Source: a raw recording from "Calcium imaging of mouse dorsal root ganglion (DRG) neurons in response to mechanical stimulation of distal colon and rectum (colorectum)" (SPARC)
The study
The authors image mouse dorsal root ganglia (DRGs, T12 to S1) ex vivo, still connected to the colorectum, to characterise how colorectal sensory neurons respond to mechanical and chemical stimuli and map where they lie.

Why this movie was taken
It is one of many routine recordings, not chosen for its content. T13 DRG, male mouse, 18.7 weeks, zymosan group; the file name indicates mucosal shear (fluid flow along the colorectal lining). VGLUT2 sensory neurons express GCaMP6f (brighter when calcium rises); few of a ganglion's neurons serve the colon. Widefield. Top: fluorescence as deposited, reduced in size. Bottom: same field, aligned, each spot's rise over its baseline relative to its surroundings (black none, white 4%), lightly smoothed in space and time; it hides field-wide changes, and focus shifts, movement or debris can light it up. Rings or crescents there when the tissue shifts are probably dust on the optics. 175 frames, one in 12 of 2100, so brief events can be missed. No time stamps (complete recordings last about 30 to 35 s); stimulus onset and scale are not recorded.

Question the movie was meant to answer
Do any neurons in this ganglion change calcium during mucosal shear and, if so, which ones and when?

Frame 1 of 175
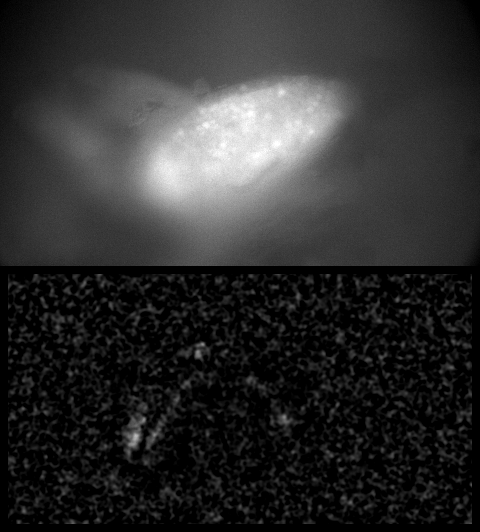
This T13 ganglion houses the cell bodies of sensory neurons whose axons split, one branch going to peripheral targets and the other to the spinal cord. The VGLUT2 neurons carry GCaMP6f, and their resting fluorescence makes the ganglion a bright oval packed with rounded somata, with fainter, blurred tissue beside one end that is probably root or nerve. Only a few of these cells should serve the colon. In such afferents, shear on the mucosa would be expected to deform endings and open mechanosensitive channels; spikes that reach the soma then open voltage-gated calcium channels, so a responding neuron should brighten as a compact, cell-sized spot and fade over perhaps a second or so as calcium is cleared. Zymosan is used to inflame or sensitise the colon, which may make afferents more excitable, but one recording cannot show that.

At this moment the ganglion looks quiet, with no convincing soma response. The clearest relative rises are a patch and a streak along the ganglion's blunt end and a spot at its upper border, where a slight tissue or focus shift would produce such signals. A weaker spot within the ganglion, near a bright soma, could be residual calcium or the same shift; its time course should help decide. Whether shear has begun is unknown.

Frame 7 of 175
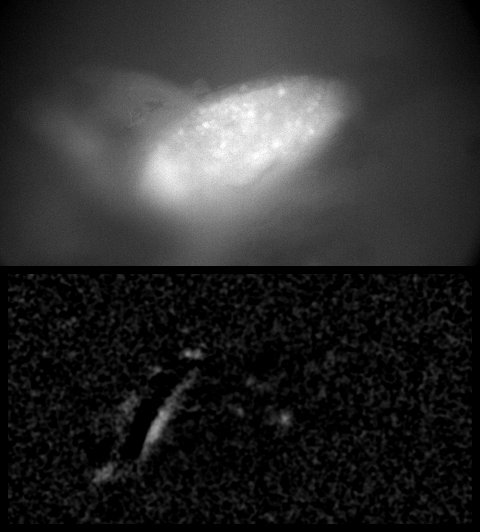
The ganglion is shifting or changing focus slightly, and no neuron begins a convincing calcium response in this interval, which lasts only about a second if the recording is of typical length. A long streak has strengthened along the blunt end, with a dark band now beside it on the outer side. A paired rise and fall spanning many cell widths fits a displaced or refocused tissue edge better than GCaMP6f brightening in individual somata. The patch at the upper border weakens, returns and fades again, as expected if the tissue is wavering. Shear at the colon could tug on the attached nerve, but bath flow or settling could do the same.

The spot beside a bright soma within the ganglion stays compact and nearly steady. That makes the fading tail of one brief burst less likely; the cell could hold raised calcium from sustained firing, or the spot could be a persistent small offset of a bright cell. A later decline independent of the edge signal would favour calcium.

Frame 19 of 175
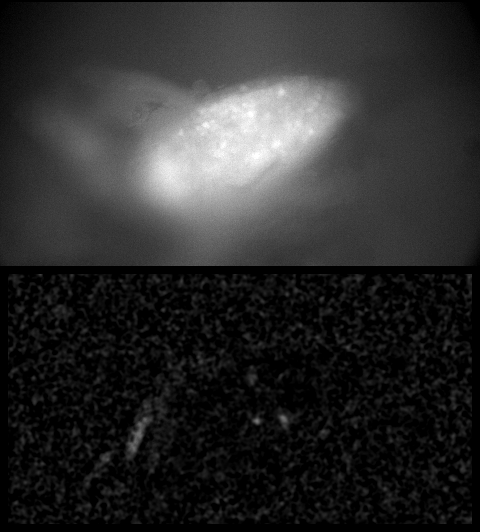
The ganglion keeps rocking, and one soma may be starting a small calcium rise. The paired rise and fall along the blunt end weakens, returns and weakens again within what is probably about two seconds, ending as a short streak nearer the outer side. Such repeated reversal supports movement or refocusing of the tissue edge; bath flow or a tug through the attached nerve could drive it, and the cause is not visible.

Within the ganglion, the earlier compact spot persists through both lulls in the edge signal. That weakens simple edge-linked motion as its cause, though a constant offset remains possible. A second, smaller spot, absent at first, appears between it and the blunt end, also at a bright soma. It shows faintly while the edge still holds its inner streak, then strengthens over the last half second, mostly before the edge swings outward. Spikes opening somatic calcium channels could produce this, and because the rise starts before the tissue takes its new position, that swing alone does not explain it. The rise is still small; persistence or a smooth decay as the edge swings back would favour a neuronal response.

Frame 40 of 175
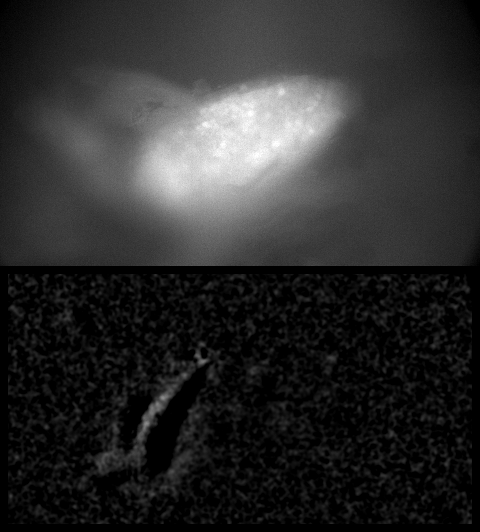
The two candidate neurons lose their small signals, which strengthens the case for brief somatic calcium rises, though it does not prove it. The first spot goes first, dropping to less than half over about a second and then lingering faintly. The newer one stays compact for about a second and a half, through a full outward swing, then sinks to background probably about three seconds after the last note. Meanwhile the blunt edge strengthens, splits and re-forms, so a staggered, one-way decline is not what simple edge-linked rocking predicts. If these were calcium rises, spiking probably slowed or stopped, and pumps and exchangers then cleared calcium from the soma. Neither cell can be tied to shear, and a slow local focus drift remains possible.

By the end the ganglion moves abruptly and more strongly: its blunt end spreads outward and loses its bright core, with a long rise along the margin and a broad fall just inside it. That pattern fits tilt or refocusing, perhaps from a pull through the nerve. No new soma response stands out, but small ones there could be masked.

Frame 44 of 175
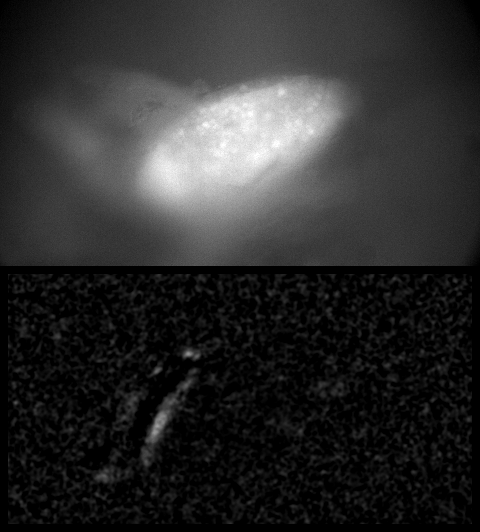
The ganglion springs back from its displacement, and no neuron shows a convincing calcium response as it does. The distorted position holds briefly, starts to ease, then reverses quickly: the broad fall inside the blunt end gives way to a narrow rise, a dark band lies outside it, and the end regains its compact bright core. In a recording of typical length this takes under a second. GCaMP6f decay in individual somata would not swap a rise and a fall across a whole edge, so this is probably elastic recoil or refocusing after a pull through the nerve or a flow disturbance; a link to shear is only a guess.

Inside the ganglion, a faint spot present during the displacement disappears as the tissue returns, and a weak, diffuse patch near the pointed end shifts along it. Both therefore look more like motion than spiking. The return also leaves no soma visibly brighter, so any activity evoked by the tug was too small or brief to detect here.

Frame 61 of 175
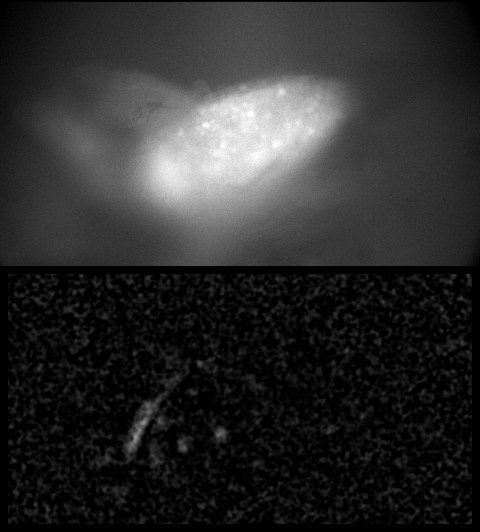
Two further somata are brightening, both nearer the blunt end than the pair seen earlier, so two different neurons may be starting small calcium rises. The ganglion first eases, then is displaced again: the rise at the blunt edge and the dark band outside it broaden abruptly, then relax slowly. During that relaxation the spot farther from the blunt end emerges faintly. The nearer one follows at once, more weakly, and both become distinct over what is probably a little more than a second. The places where the earlier pair faded show no comparable rise.

Both spots start while the edge still holds its strong inner streak, a pattern that earlier came without any signal from either cell. They go on strengthening as it weakens and swings outward. This favours spiking with calcium entry at the soma over simple edge motion, although a slow local focus drift could also bring out bright somata. If they are responding, the delay after the displacement could reflect shear, a pull on the nerve or spontaneous firing; nothing here separates these.

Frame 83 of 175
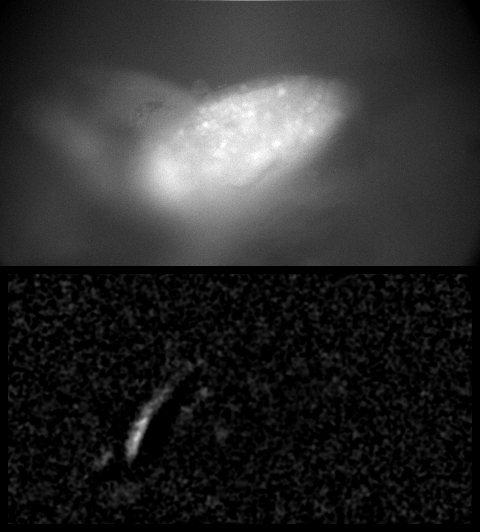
The two newer candidate neurons part ways: the cell nearer the blunt end loses its signal within about a second, while the one deeper in the ganglion holds a compact rise for longer. The deeper cell peaks, then declines slowly to about half over what is probably three seconds and is still above background at the end. It stays distinct while the edge pattern flips between outer and inner streaks, so simple edge rocking explains it poorly; tapering spiking, with calcium cleared a little faster than it enters, fits better.

The nearer spot vanishes as the edge flips inward, as a focus effect might, but it does not regain its strength when the outer streak returns. Still deeper, the small soma that brightened second near the start gives a faint signal for about two seconds, too weak to call firing with confidence. The ganglion keeps rocking and ends with a strong outer streak and a broad fall inside it. A faint new spot beside that fall begins with a strong outward displacement and is probably motion. No link to shear can be established.

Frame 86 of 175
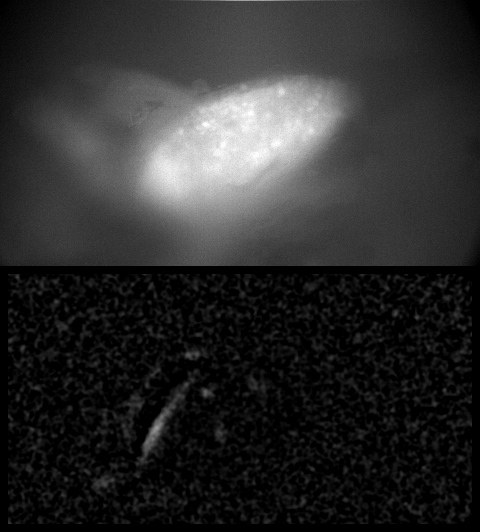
The ganglion rocks back the other way, and one soma near the blunt end keeps a faint, compact signal throughout. In what is probably about half a second, the outer streak weakens, the broad fall inside it fills in, and a streak appears farther inside with a dark band now on its outer side. Such a quick reversal along the whole margin again fits recoil or refocusing, and the patch that appears at the upper border probably belongs to the same movement.

The spot I attributed to motion persists beside a bright soma as the edge pattern reverses, so that reading now looks less secure. A small calcium rise outlasting the movement is possible, since clearance from a soma is slower than this swing, but so is a residual offset of a bright cell. Weaker glows deeper in the ganglion, one of which comes and goes, are too faint to call renewed firing. A smooth decay of the persistent spot would favour calcium; nothing yet ties it to shear.

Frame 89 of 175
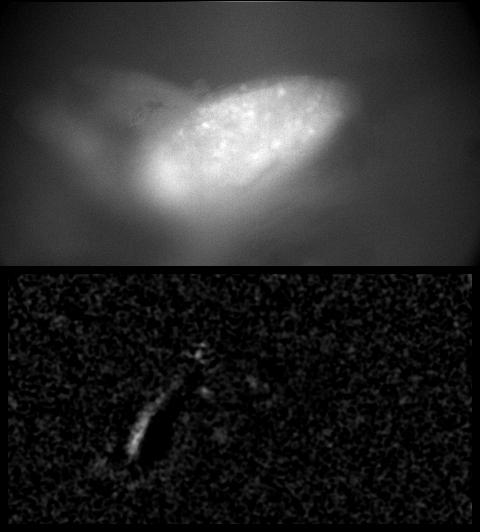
The ganglion swings outward again, and no neuron starts a clear calcium response. Over what is probably about half a second, the inner streak at the blunt end weakens as an outer one appears. The outer streak then lengthens along the margin, with a broad fall inside it, while the blunt end blurs and spreads slightly. This repeats the earlier displaced state, so the tissue is probably being rocked by a recurring tug or flow; whether colorectal shear drives it is unknown.

The compact spot near the blunt end survives this second reversal with little change. That argues further against simple edge motion. It was absent through the earlier swings, so it is not a constant offset of a bright soma; sustained firing or a lasting local refocusing that began with the recent displacement both remain possible. Two weaker glows deeper in the ganglion sharpen slightly, then soften, too little to call spiking. The upper-border patch also persists as the edge reverses, so my linking it to the previous swing now looks less secure; its broken shape still suggests surface tissue or debris rather than one soma.

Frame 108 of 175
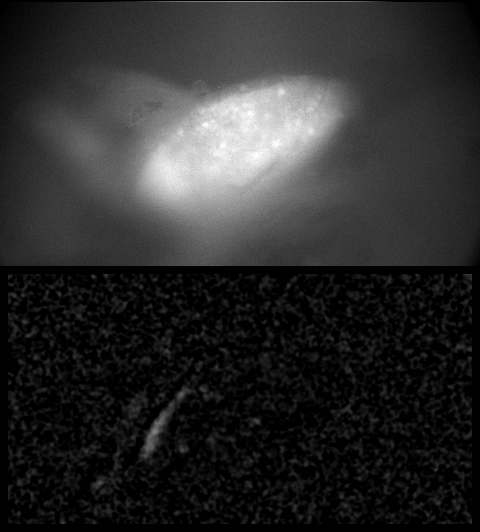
The ganglion stays in its outward-displaced position for most of what is probably three seconds, then swings back, and no neuron gives a secure calcium response. The outer streak lengthens midway as a diffuse rise appears inside the broad fall, suggesting a deeper displacement. It then eases and is replaced by a weaker inner streak, as expected if the tissue recoils or refocuses.

The soma near the blunt end keeps its compact signal while the ganglion is displaced, dimming and recovering once. It then falls to less than half, starting about half a second before the swing back. The return alone therefore does not explain the loss, but the uneven course is not a clean burst and decay either.

Deeper in the ganglion, the neuron that had been declining slowly since its earlier rise brightens again, roughly doubling to a peak around the strongest displacement, then drops to background while the outer streak mostly persists. This could be renewed spiking followed by calcium clearance, but its overlap with that displacement leaves motion open. A fainter spot between it and the blunt end follows slightly later, inside the diffuse rise, where motion is likelier. No signal can be tied to shear.

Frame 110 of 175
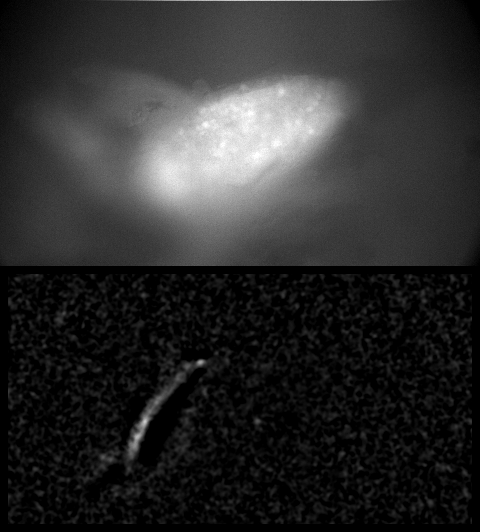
The ganglion swings outward again, quickly, and one deeper soma shows a brief, compact signal that may be a small calcium rise. In what is probably less than half a second, the inner streak at the blunt end gives way to two thin, weak ones. A strong outer streak with a broad fall inside it then forms as the blunt end blurs and spreads. The tissue thus passes through a near-neutral position on its way to the displaced one, which again fits a tug or flow disturbance rather than firing along the margin.

The deeper soma's spot, faint at first, is sharpest when the edge signals are weakest, then dims as displacement grows. Strong displacement therefore does not explain the spot, and a few spikes could have admitted calcium. But its peak is only momentary, and a cell passing through best focus could look the same. A slow fade in a stable position would be better evidence; no link to shear is visible.

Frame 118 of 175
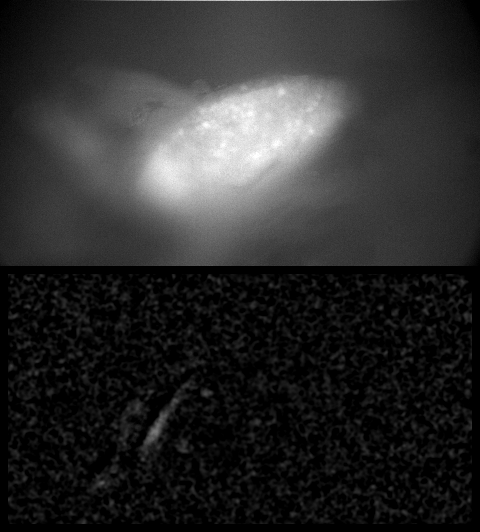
The ganglion relaxes from its displaced position over what is probably about one and a half seconds, and no neuron shows a secure calcium response. The outer streak peaks early, shortens and weakens in steps, divides into a blurred outer band and a thin inner one, and ends as an inner streak with a dark band outside it. This return is slower than the outward swing, as if a pull or flow were released gradually; its source is not visible.

The deeper soma brightens again as the tissue nears neutral and is dimming, though not gone, by the end. It also peaked near neutral on the outward swing, so passage through best focus fits this interval. But it is the same small soma as the second spot near the start, which stayed bright through a full outward swing. Edge position therefore does not set its signal by itself, and a few spikes remain possible.

Near the blunt end, the earlier soma, dimmed but never quite lost, strengthens as displacement eases and outlasts the edge reversal. This is opposite to its decline around the previous return, so a simple position-dependent offset fits poorly, but the signal is too weak to establish firing or any link to shear.

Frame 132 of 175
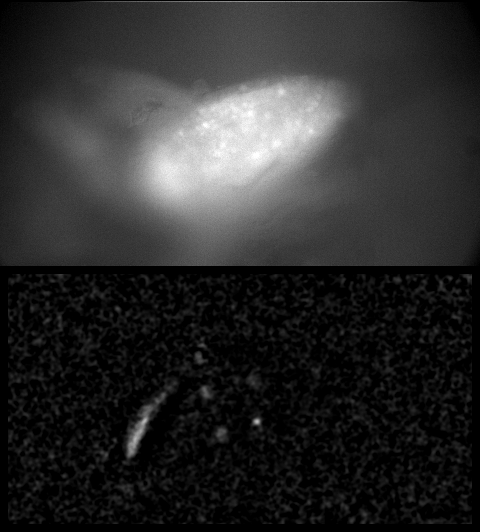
At least one deeper neuron is probably starting a small calcium rise while the ganglion keeps rocking. In what is probably about two and a half seconds, the edge signal goes from inner to outer, back to a stronger inner streak with a dark band outside it, then outward again. A compact spot deep in the ganglion, gone by the middle of this interval, appears during that stronger inward swing and brightens as the swing eases and reverses. It is the same soma as the second spot near the start, and its signal is now larger than it was then. The earlier outward position in this interval showed no such spot, so edge position alone explains it poorly; spikes admitting calcium at the soma fit better, though a local focus drift could too.

A broader, dimmer spot between it and the blunt end began strengthening about half a second earlier. It is the neuron that brightened in the middle of the recording, when the deep soma was faint or silent, and it was itself silent during the deep soma's first episode. That history suits two separately active neurons better than one shared focus shift. The soma near the blunt end strengthens early and then stays visible through every reversal, further weakening a position-dependent explanation. A link to shear remains unproven.

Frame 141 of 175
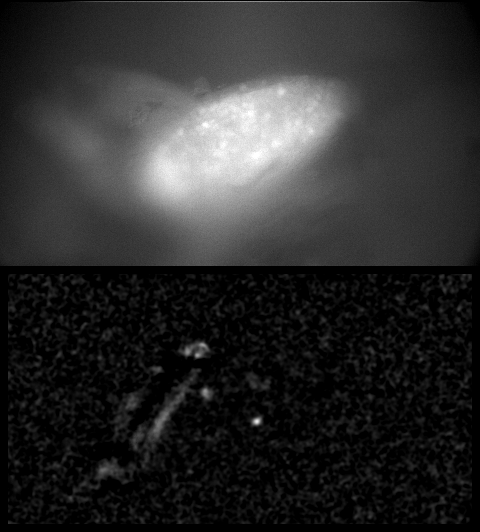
The deeper neuron reaches the peak of its calcium rise and holds it while its dimmer companion loses its own. Over what is probably about one and a half to two seconds, the deeper soma brightens by a further half as the outer edge streak weakens, then stays near that level. It remains bright when the edge abruptly flips to an inner streak with a dark band outside it. Edge-linked rocking therefore explains it poorly; continued spiking, with calcium entry first exceeding and then balancing clearance, is the likelier reading, though a local focus drift is not excluded. The broader spot between it and the blunt end falls to about half before the flip begins and is nearly gone by its end, so the flip did not start that decline. The two somata thus rise and fall on different schedules, as separate neurons would.

The soma near the blunt end becomes stronger and more compact, gaining nearly half as its edge surroundings change. A constant offset does not fit, but slow drift or steady firing could. The upper-border patch grows into a crescent as the tissue shifts, so dust on the optics now seems likelier than surface tissue. Shear remains unlinked.

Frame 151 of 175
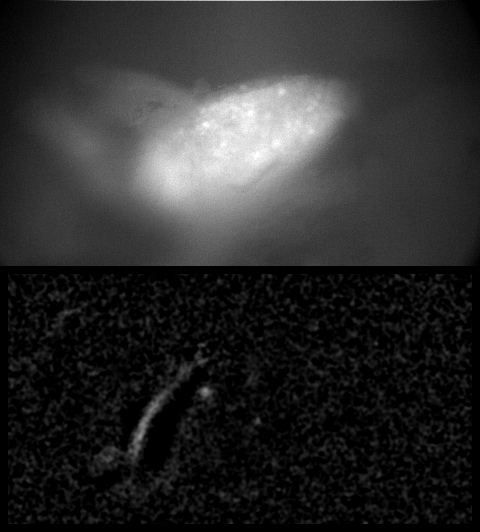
The deeper neuron is now losing its calcium rise, and the way it fades is the best evidence so far for real activity. Its compact spot dims step by step over what is probably nearly two seconds, to a little under a third of its peak. The decline begins while the blunt edge still holds its inner streak, and continues as the edge flips outward, back inward and out again. The spot does not recover when the inner streak returns, so a focus offset tied to edge position explains it poorly. More likely, spiking slowed or stopped, and pumps and exchangers cleared calcium from the soma faster than it entered; a slow local drift cannot be ruled out.

The soma near the blunt end stays compact and almost unchanged, even through the strong final displacement with its broad fall alongside. Since it strengthened earlier, a slow drift into focus or steady firing would both fit, rather than a constant offset. The ganglion's rocking continues, and the deeper cell's fade begins before its next outward swing, so neither that swing nor shear can be identified as what ended the response.

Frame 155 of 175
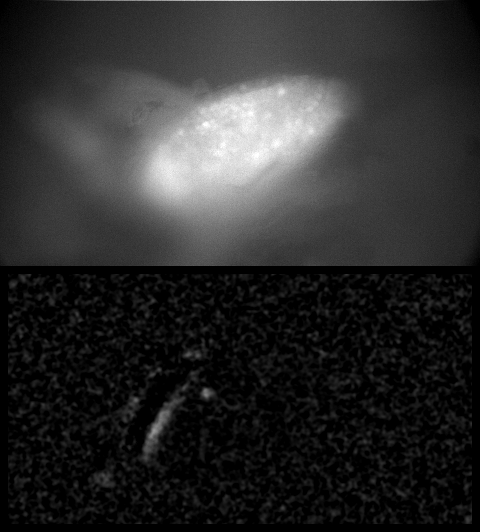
The deeper neuron's calcium signal has now sunk almost to background and stays there, completing the decline that began earlier. Its last clear trace is lost while the ganglion is still displaced outward. It does not reappear as the tissue swings back and an inner streak with a dark band outside it re-forms at the blunt end, an edge pattern in which this soma was bright during its rise. That further favours a spell of spiking followed by calcium clearance over edge-linked refocusing, though slow local drift remains possible.

The swing itself takes probably under a second: the outer streak briefly strengthens, then weakens through a near-neutral position before the inner one forms, as in earlier recoils. The soma near the blunt end stays compact and about equally bright throughout. It has brightened unevenly since the middle of the recording without any fast rise or decay, so it could be firing steadily or drifting into focus, and it is not a clear responder. No new soma brightens, and nothing ties either cell to shear.

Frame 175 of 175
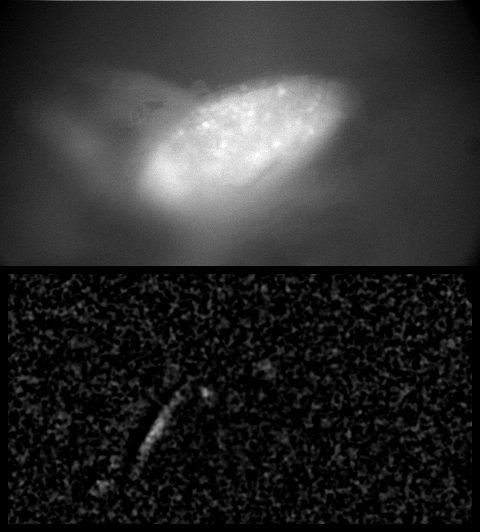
The ganglion ends the recording fairly settled, and one soma near the blunt end reaches its brightest. For probably three to four seconds, the inner streak and outer dark band at the blunt end vary in strength, with weak outer bands at times, but never flip. The pull or flow that rocked the tissue has probably weakened, though a lasting focus offset remains.

The soma near the blunt end gains about half again over some two seconds, while the tissue is quiet, then slips back by about a fifth. Rocking therefore does not drive this last gain. Slow firing that lets calcium build up could explain it, but so could gradual axial drift, and it lacks the fast rise that would settle the matter.

Deeper inside, a diffuse glow appears as the edge pattern strengthens, then fades over about two seconds and is faint again at the end. It begins with a dark patch beside it, so a shifted bright soma explains it better than spiking; brief firing remains possible.

Overall, the deep neuron that brightened and faded earlier stays silent here and remains the best candidate for real activity. Without stimulus timing, no cell can be called shear-responsive.

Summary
A T13 ganglion holds sensory-neuron somata whose peripheral axons reach organs, for a few of them the colon. Spikes reaching a soma open voltage-gated calcium channels; GCaMP6f brightens, then dims as pumps and exchangers clear calcium. Times assume a 30–35 s recording, about 0.17–0.2 s per frame shown.

Most somata showed no detectable change. The ganglion itself rocked by about 1% of its length or less: paired rises and falls along its blunt end reversed repeatedly, with an abrupt displacement near frame 40 (about 7–8 s), recoil by frame 44, and further swings until about frame 155 (27–31 s). It then stayed fairly settled.

Five somata gave small, slow, cell-sized signals. One was bright from the start and faded by about frame 40. A small deep soma beside it brightened at frames 12–33, weakly at 60–73 and 108–119, and most strongly at 126–152 (22–30 s), peaking near frame 137 at almost 3%. A third, nearer the blunt end, was raised at frames 54–105 and again at 122–140. A fourth, nearer still, brightened briefly around frame 61 and again, in step with movement, around 100 and 119. A fifth, about as far from the blunt end as the third but nearer the upper border, was silent until frame 73, then brightened unevenly to a maximum near frame 169.

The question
Partly answered. The small deep neuron probably changed its calcium: in its last episode it rose over about two seconds, peaked near frame 137, was still bright at 141 and faded almost to background by 155, through repeated reversals of the edge. The same soma had brightened early in the recording. The third soma is the next best candidate, with two separate episodes. The first and fourth are weaker, and the fifth is a slow riser that drift could explain. None is clearly a shear response. Shear onset is unrecorded, and the same deep soma is also bright at the start of this ganglion's recording labelled as probable distension, then fades, so its activity is not specific to shear and may be spontaneous. Earlier colorectal work counted transients that rose 3% within 200 ms (PMC6513768), faster than anything resolved here, and mucosal afferents are described as usually silent at rest with brief bursts to stroking (PMC6288476). In another mouse's T13 shear recording, one soma rose to the 4% limit of the display within about a second; nothing here is as clear. Brief responses could have been missed.

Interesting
1. The deep neuron's last signal lasted about five seconds, with a slow rise, a short plateau (frames 135–142) and a stepwise fade. This could mean sustained or irregular firing rather than one spike burst. Moderate confidence in activity, low in firing pattern. Test with simultaneous soma or nerve recording, full-rate imaging and tetrodotoxin, remembering that some nociceptors have resistant sodium channels.

2. The somata brightened at different times: the third was silent in the deep soma's first episode and strong when the deep one was weak, and only late did they overlap, the third starting and fading first. This argues against one shared focus shift and gives little support for a shared input. Coupling through satellite glia, which increases in mouse ganglia after colonic inflammation (PMC4602093), is possible for the late overlap only. Low confidence. Test with repeated trials, a calcium-insensitive reference fluorophore and gap-junction blockers.

3. The ganglion rocked irregularly and then settled. Colonic contractions might pull it through the attached nerve, but bath flow could do the same. High confidence in movement or refocusing, low in cause. Test by filming colon and ganglion together, with flow off, the nerve slackened, or smooth muscle relaxed with nifedipine; that drug also blocks neuronal calcium channels, so use it only to judge movement.

